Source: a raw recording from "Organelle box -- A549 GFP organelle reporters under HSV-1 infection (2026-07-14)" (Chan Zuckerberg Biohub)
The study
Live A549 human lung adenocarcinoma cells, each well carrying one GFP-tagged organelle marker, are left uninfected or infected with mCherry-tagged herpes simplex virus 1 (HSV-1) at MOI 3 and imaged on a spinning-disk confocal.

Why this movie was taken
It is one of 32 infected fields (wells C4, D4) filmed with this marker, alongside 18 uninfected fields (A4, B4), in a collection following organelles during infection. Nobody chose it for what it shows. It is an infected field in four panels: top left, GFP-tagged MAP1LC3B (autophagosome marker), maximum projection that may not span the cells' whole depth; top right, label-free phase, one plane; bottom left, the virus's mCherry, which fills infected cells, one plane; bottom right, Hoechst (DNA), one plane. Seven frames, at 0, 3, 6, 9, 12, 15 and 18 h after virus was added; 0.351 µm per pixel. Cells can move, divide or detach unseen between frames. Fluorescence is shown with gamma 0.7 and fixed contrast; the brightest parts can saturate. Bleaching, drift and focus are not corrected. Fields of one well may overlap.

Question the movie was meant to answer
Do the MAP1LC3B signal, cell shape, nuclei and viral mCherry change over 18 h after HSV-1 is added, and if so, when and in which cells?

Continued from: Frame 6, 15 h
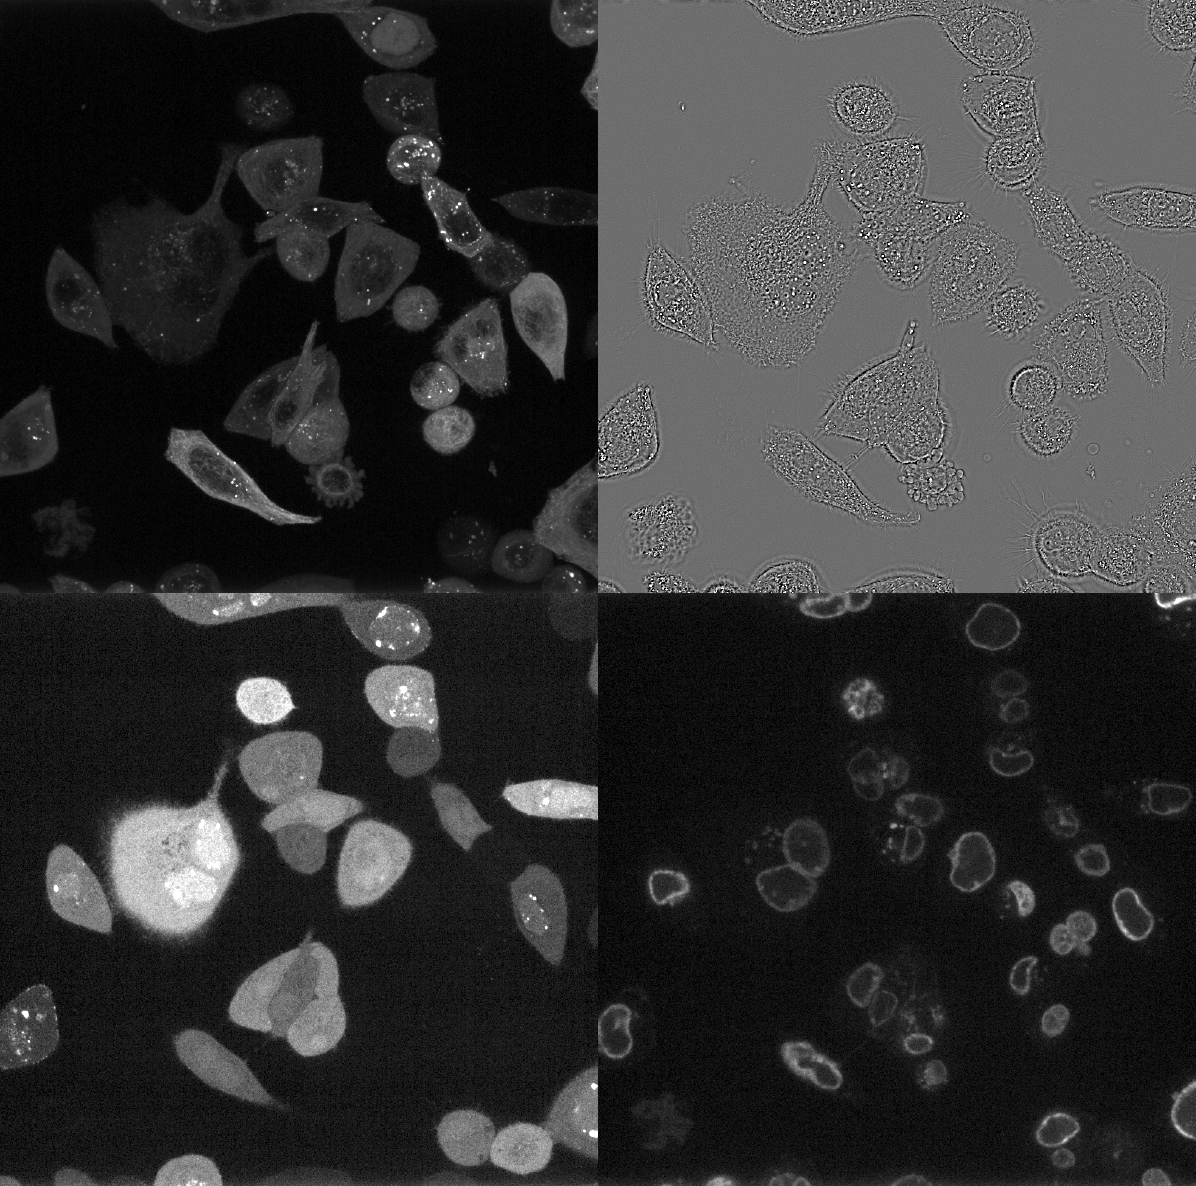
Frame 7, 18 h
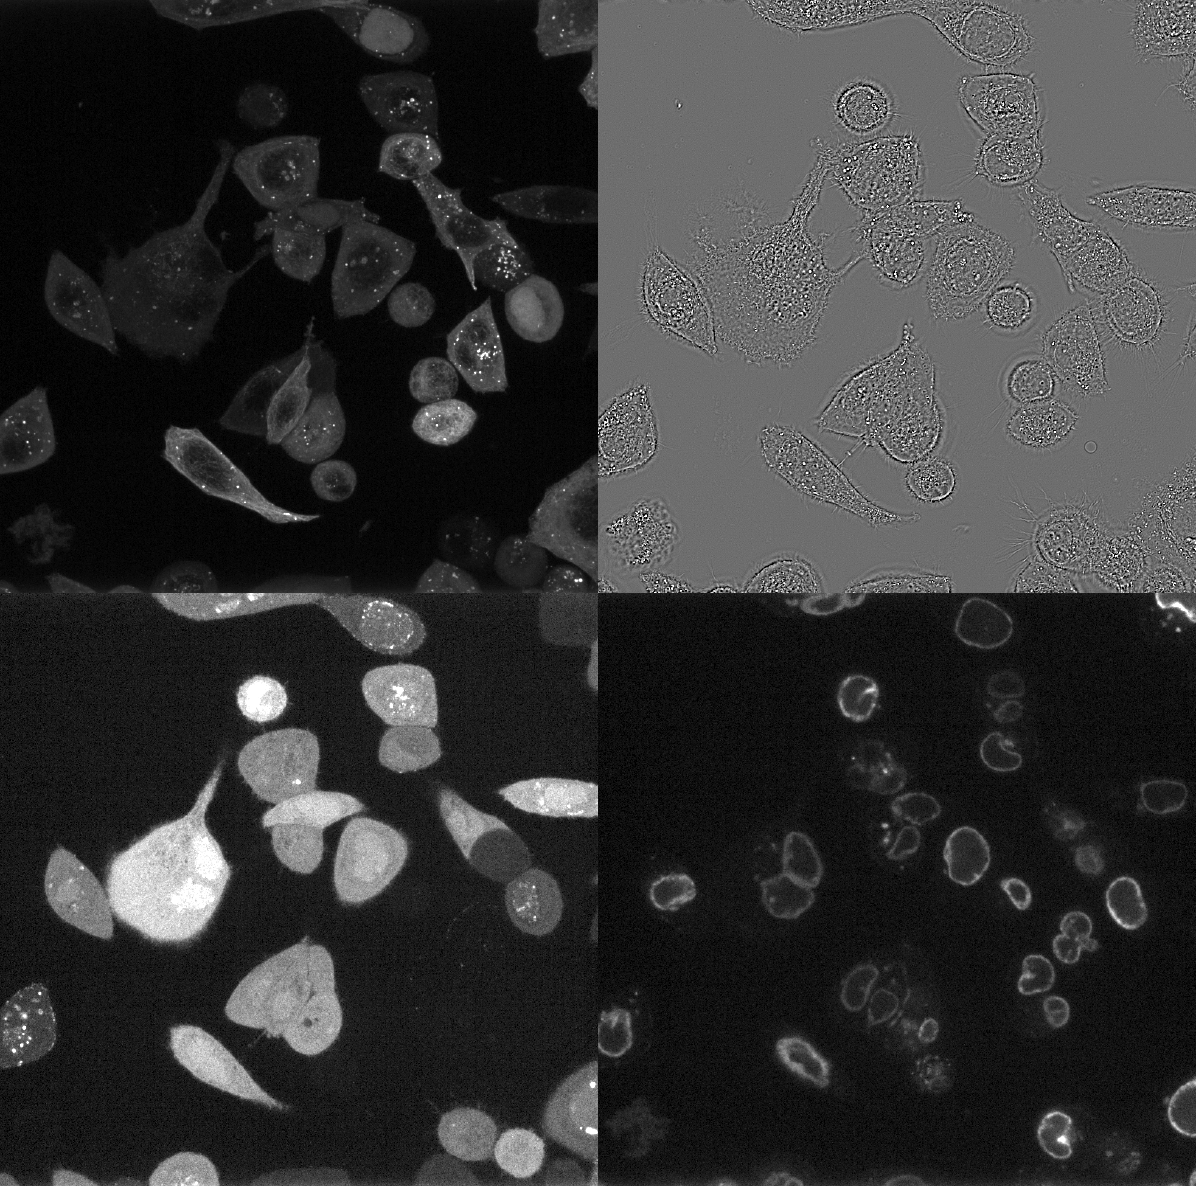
HSV-1 expression is still recruiting cells at 18 h, and late starters are catching up. The lower cluster's narrow overlying cell now nearly matches its neighbours in mCherry, and the elongated cells left of that cluster and in the upper chain brighten strongly. The chain's next cell turns clearly positive while filling with bright MAP1LC3B puncta, again fitting early accumulation. The triangular cell below it also doubles its bright puncta with at most a trace of mCherry, so strong expression is not required.

Nuclear MAP1LC3B spreads to more cells. The tapered cell at the chain's end has rounded, and GFP now exceeds cytoplasmic levels over its nucleus, while its mCherry foci multiply; thickening may contribute there. A flat, strongly mCherry-positive cell in the central cluster switches too, from a dark nucleus at 15 h to one brighter than its cytoplasm, without foci or rounding. In the top cell the ratio rises further, to more than three. Thickness alone is therefore an unlikely explanation.

The binucleate cell retracts its broad margin. The bright round cell above the cluster keeps rim-like Hoechst and mCherry concentrated over its nucleus, so it has not collapsed, although its diffuse GFP fades further.

Two formerly blebbed cells, the small one right of the cluster and the one dying since 0 h, have become smooth and round and now show a trace of mCherry, which does not establish recovery. The upper of the paired round cells has a chromatin rim and none.

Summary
HSV-1 takes over the nucleus to express and replicate its genome, while autophagy (formation and lysosomal clearance of autophagosomes) continues in the cytoplasm. At 0 h no cell showed mCherry, and MAP1LC3B puncta already varied between cells. By 3 h several cells had contracted, mCherry was barely detectable in the teardrop and binucleate cells, and the latter's chromatin had begun to form a rim. By 6 h a subset expressed mCherry with rim-like Hoechst, probably because replication compartments displaced chromatin. From 9 to 18 h expression rose and reached further cells, probably reflecting unequal dose, entry time or permissiveness, with later spread possible; in several cells the rim preceded clear mCherry. Puncta filled some cells at low mCherry and declined in several as expression strengthened. At 15 to 18 h MAP1LC3B-GFP moved into three infected nuclei. Diffuse GFP had dimmed in the brightest reporter cells, where host shutoff, turnover or bleaching could contribute. Rounding was often reversible: the binucleate cell respread by 6 h and the spindle-shaped cell by 9 h, though the latter rounded again by 15 h. One cell probably divided faultily around 3 h, and its likely daughters were joined by a chromatin bridge at 12 h. Collapse of a strongly expressing cell was not established.

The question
Largely yes for mCherry, nuclei and shape. Expression is barely detectable at 3 h, established in a subset at 6 h and widespread by 15 to 18 h, with chromatin rims from 3 to 6 h. In three uninfected fields of the experiment cells spread and covered more area; in the two examined most closely nuclei multiplied, and none formed such rims or turned mCherry-positive. Two other infected fields also lost covered area and gained rims, so contraction and rims go with infection as populations, although single cells round or bleb before detectable mCherry. MAP1LC3B changes differ by cell: puncta accumulate in some low-mCherry cells (9, 15 and 18 h) and decline in others as mCherry rises (12 h), but also increase with no more than a trace of mCherry (6 and 18 h). Puncta per cell area fell by roughly 40 to 50% in uninfected fields over 18 h and less in this one; contraction, which stacks puncta in projection, could explain that. Diffuse GFP also faded in uninfected fields to varying degrees. Without a flux measurement, puncta changes cannot be assigned to formation or clearance, and three-hour gaps leave some cell identities uncertain.

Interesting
1. MAP1LC3B-GFP exceeds cytoplasmic levels over three nuclei: the top cell (15 to 18 h), and the tapered chain-end cell and a flat central cell (18 h). All are mCherry-positive; only the first two have mCherry foci. No uninfected nucleus measured at 12 to 18 h showed this so strongly. Infection may retain it in the nucleus or alter the nuclear barrier. Sure of the signal, fairly sure of the location, since the flat cell is not thick, but this is a projection. Test with z-stacks, free GFP and a lipidation-defective mutant.

2. Chromatin rims can precede the reporter. The chain's next cell has a rim with trace mCherry at 15 h and is clearly positive at 18 h, and the upper of the paired round cells has a rim without detectable mCherry at 18 h. They may be infected before the reporter is visible, or stressed or dying. Fairly sure of the order, unsure of the cause. Test by staining ICP4, ICP8 and cleaved caspase-3.

3. mCherry is strongly punctate in some cells but mostly diffuse in others. Foci lie over the nuclei in the binucleate and top cells, while the left-edge cell also has spots along its margin from 9 h. They could mark viral assemblies or aggregates, and the marginal ones virus at the cell surface. Sure of the difference, unsure of its meaning. Test by co-staining capsid protein, ICP8 and LAMP1.

